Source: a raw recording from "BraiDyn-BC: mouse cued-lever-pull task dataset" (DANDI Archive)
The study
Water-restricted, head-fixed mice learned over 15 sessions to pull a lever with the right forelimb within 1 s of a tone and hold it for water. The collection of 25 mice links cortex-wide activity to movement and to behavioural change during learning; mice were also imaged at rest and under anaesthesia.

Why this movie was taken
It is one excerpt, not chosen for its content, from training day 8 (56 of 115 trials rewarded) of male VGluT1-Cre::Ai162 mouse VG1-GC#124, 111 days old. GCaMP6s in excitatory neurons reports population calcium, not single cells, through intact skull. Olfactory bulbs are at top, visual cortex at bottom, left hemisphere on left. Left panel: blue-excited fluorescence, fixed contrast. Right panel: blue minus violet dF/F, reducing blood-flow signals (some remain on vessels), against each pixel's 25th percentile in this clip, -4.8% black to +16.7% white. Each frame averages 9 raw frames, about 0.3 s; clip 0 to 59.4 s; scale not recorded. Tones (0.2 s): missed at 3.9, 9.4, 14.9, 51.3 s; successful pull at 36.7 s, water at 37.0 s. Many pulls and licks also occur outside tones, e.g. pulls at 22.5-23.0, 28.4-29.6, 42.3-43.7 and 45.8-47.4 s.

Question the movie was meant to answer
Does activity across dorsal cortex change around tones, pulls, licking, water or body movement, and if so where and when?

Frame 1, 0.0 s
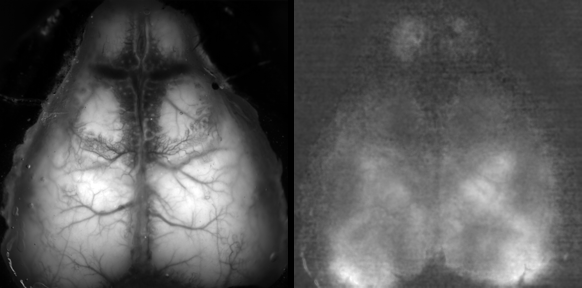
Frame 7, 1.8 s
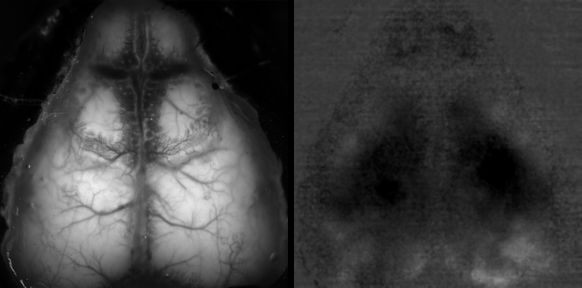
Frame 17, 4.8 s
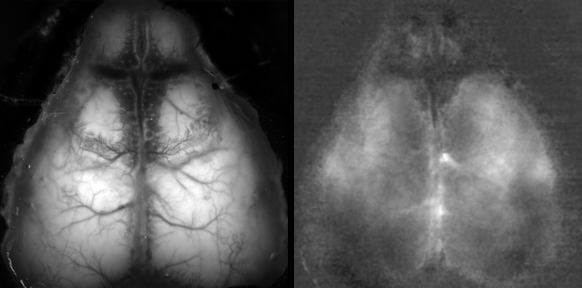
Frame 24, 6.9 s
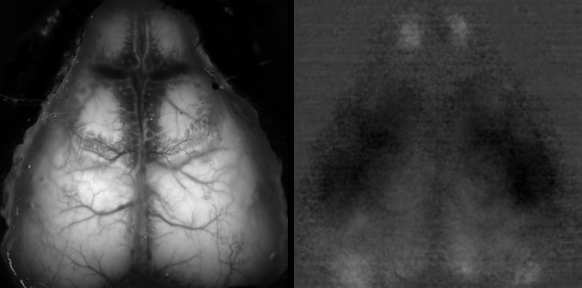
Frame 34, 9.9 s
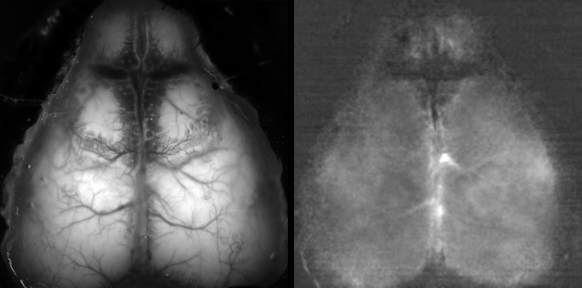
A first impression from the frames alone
A small, sharply bounded site of suppression recurs where one of the strongest movement-related foci later appears. Frames show: a compact trough at 1.8 s that is isolated and nearly round at 3.3 s, when surrounding cortex is only mildly low. A trough at a closely similar site returns at 25.2 s. A strong focus occupies about this place at 37.2 and 57.6 s. Inference: the local network of one body-part map may be actively silenced, or lose its tonic input, when that body part is still or unloaded. The focal shape is harder to explain by a global arousal drop. A local blood-volume rise after activity at this site could also produce it.

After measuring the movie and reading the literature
Body-touch cortex goes quiet in a spot
In some pauses between movements, a small round patch of mouse cortex, probably the map of the hindlimb and trunk, drops below its surroundings, and nearly the same patch can light up when the mouse moves.

What would decide the cause was not available: atlas registration, hindlimb video or force, the raw violet channel and interneuron imaging. Body-part identity is inferred from position, and mechanism is untested.

What is seen: in this head-fixed mouse a round patch of left parietal cortex, about 25 px across and probably the hindlimb/trunk map, falls below its surroundings in 21 of 199 frames, in 4 episodes. The first runs from 1.8 to 4.5 s and is most isolated at 3.0-3.9 s. Others come near 25, 27.6 and 32 s. Most of the patch lies inside the corrected foci at 37 and 57 s. Blue does not confirm those two foci locally, though it shows a focus at 21.0 and 53.7 s. The edge is graded and the right side takes part variably.

Could processing make it? Averaging 9 frames only blurs time. The 25th-percentile baseline makes 'below zero' relative, and clipping at -4.8% hides depth, but the dip is present in unclipped blue. The local filter can turn a bright surround into a hole, as at frames 15-16, but not at 3.0-3.9 s, when blue at the spot is about -3%. One 60 s excerpt per mouse limits any rate. Motion is excluded; a global drop is not enough. Blood volume is unlikely, though estimated violet is mixed in frames 7-10.

Repeats: 5 of 5 other movies have such frames near the site, including the anaesthetised one on the left, which speaks against posture as the only cause. In 4 of 4 task movies corrected contrast tracks movement at both sites (8 of 8, rho 0.57-0.76) and is low before onsets; at rest only 1 of 2 sites tracks movement and the timing fails. In the main movie only 3 of 8 still bins are low, 5 of 13 onsets have a clear preceding trough, and blue alone does not track movement (rho 0.03).

The most economical reading, about 60%, is a map with a large dynamic range that falls to its low end in some pauses. Sites with high peaks tend to have deep troughs in 6 of 6 movies, so the coincidence of trough and focus is largely expected. Active silencing or unloading, the first reader's idea, is possible but not shown.

The source paper passages read do not mention it. The nearest opened paper, PMC10986998, reports that limb somatosensory areas best separate running from rest; what remains new is only the compact recurring dip below neighbours. PMC8285666 shows focal, causal suppression of another body map. I score this as real, repeatable and mostly ordinary.

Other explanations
1. Active local inhibition. For: the site stays low while neighbours rise at frames 15, 86 and 109. Against: simple lack of drive fits as well; slow GCaMP6s and 0.3 s averaging cannot order events; no interneuron signal. About 10%.
2. Spontaneous local down-state independent of posture. For: 17 left frames under anaesthesia, and 5 of 8 still bins without a trough. Against: movement relation at 8 of 8 task sites (corrected signal). About 20%.
3. Blood-volume rise after activity. For: troughs often follow activity by 1-3 s; estimated violet local contrast was negative in frames 7-10 (-0.28 to -1.11), although clipping of the corrected panel biases that estimate downward. Blue/corrected ratio was as low as 0.75-0.76 at two sites, so part of those troughs comes from violet. Against: in most later trough frames estimated violet is near zero or raised (-0.2 to +0.7), and a blood rise would lower violet. About 5%; not excluded as a minor part.
4. Display, baseline or averaging. See the full report. About 5% as main cause.
5. Global drop through a high-gain patch. Spot gain on the global signal 1.20 against median 0.96; after regression residuals still reach -1.8 to -3.1 SD at frames 7-13, -1.4 to -1.7 at 84-86, 93 and 109. Contributes; not enough.
6. Brain motion: 0.02 px or less. Rejected.

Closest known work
Nearest opened: PMC10986998 (passages). Same: forelimb and hindlimb somatosensory areas carry most information about running versus rest in cortex-wide calcium imaging. Differs: treadmill; the passages read do not describe compact troughs. Left as new: only the description of compact, recurring dips of this site below its neighbours in pauses.
PMC8285666 (opened, passages): focal deactivation of orofacial sensorimotor cortex, confirmed by spiking and causally linked to withholding licking. Differs: other body part, brief, stimulus-triggered.
PMC7026117 (opened, passages): spontaneous hindlimb motifs in voltage imaging. Differs: depolarisations, not troughs.
PMC9671502 (not opened; opening only): cortex-wide pre-movement dynamics in self-initiated lever pulls; may already describe pre-pull falls in limb cortex.
PMC4686423 (not opened): thalamic reticular activation and local slow waves; possible mechanism only.

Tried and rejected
Haemodynamic origin: violet estimated by inverting the blue display and subtracting the corrected panel; no violet fall in most trough frames, but negative estimates in frames 7-10. The apparent violet drop at 37 s is not interpretable because blue is saturated; the one at 57 s was not checked.
Global drop: focal residual remains. Motion, duplicates: none.
'Still means suppressed': rejected as a rule (3 of 8 still bins).
Anaesthesia as a negative control: came out against a posture account (17 left frames); shapes there were not closely checked.
Automatic trough detection gave 97-758 local minima per movie all over cortex, so local troughs are not special to this site.
An automatic 'strongest focus' picked antero-lateral cortex in the main movie, not this site, so fixed sites were used in a check. They were chosen by eye after seeing troughs, so trough counts are not independent. One left site (rec_16130769) has blue below corrected depth (-7.0 against -4.1), unexplained. Shift p values use one clip each.
Literature: 10 searches; none found the exact result.

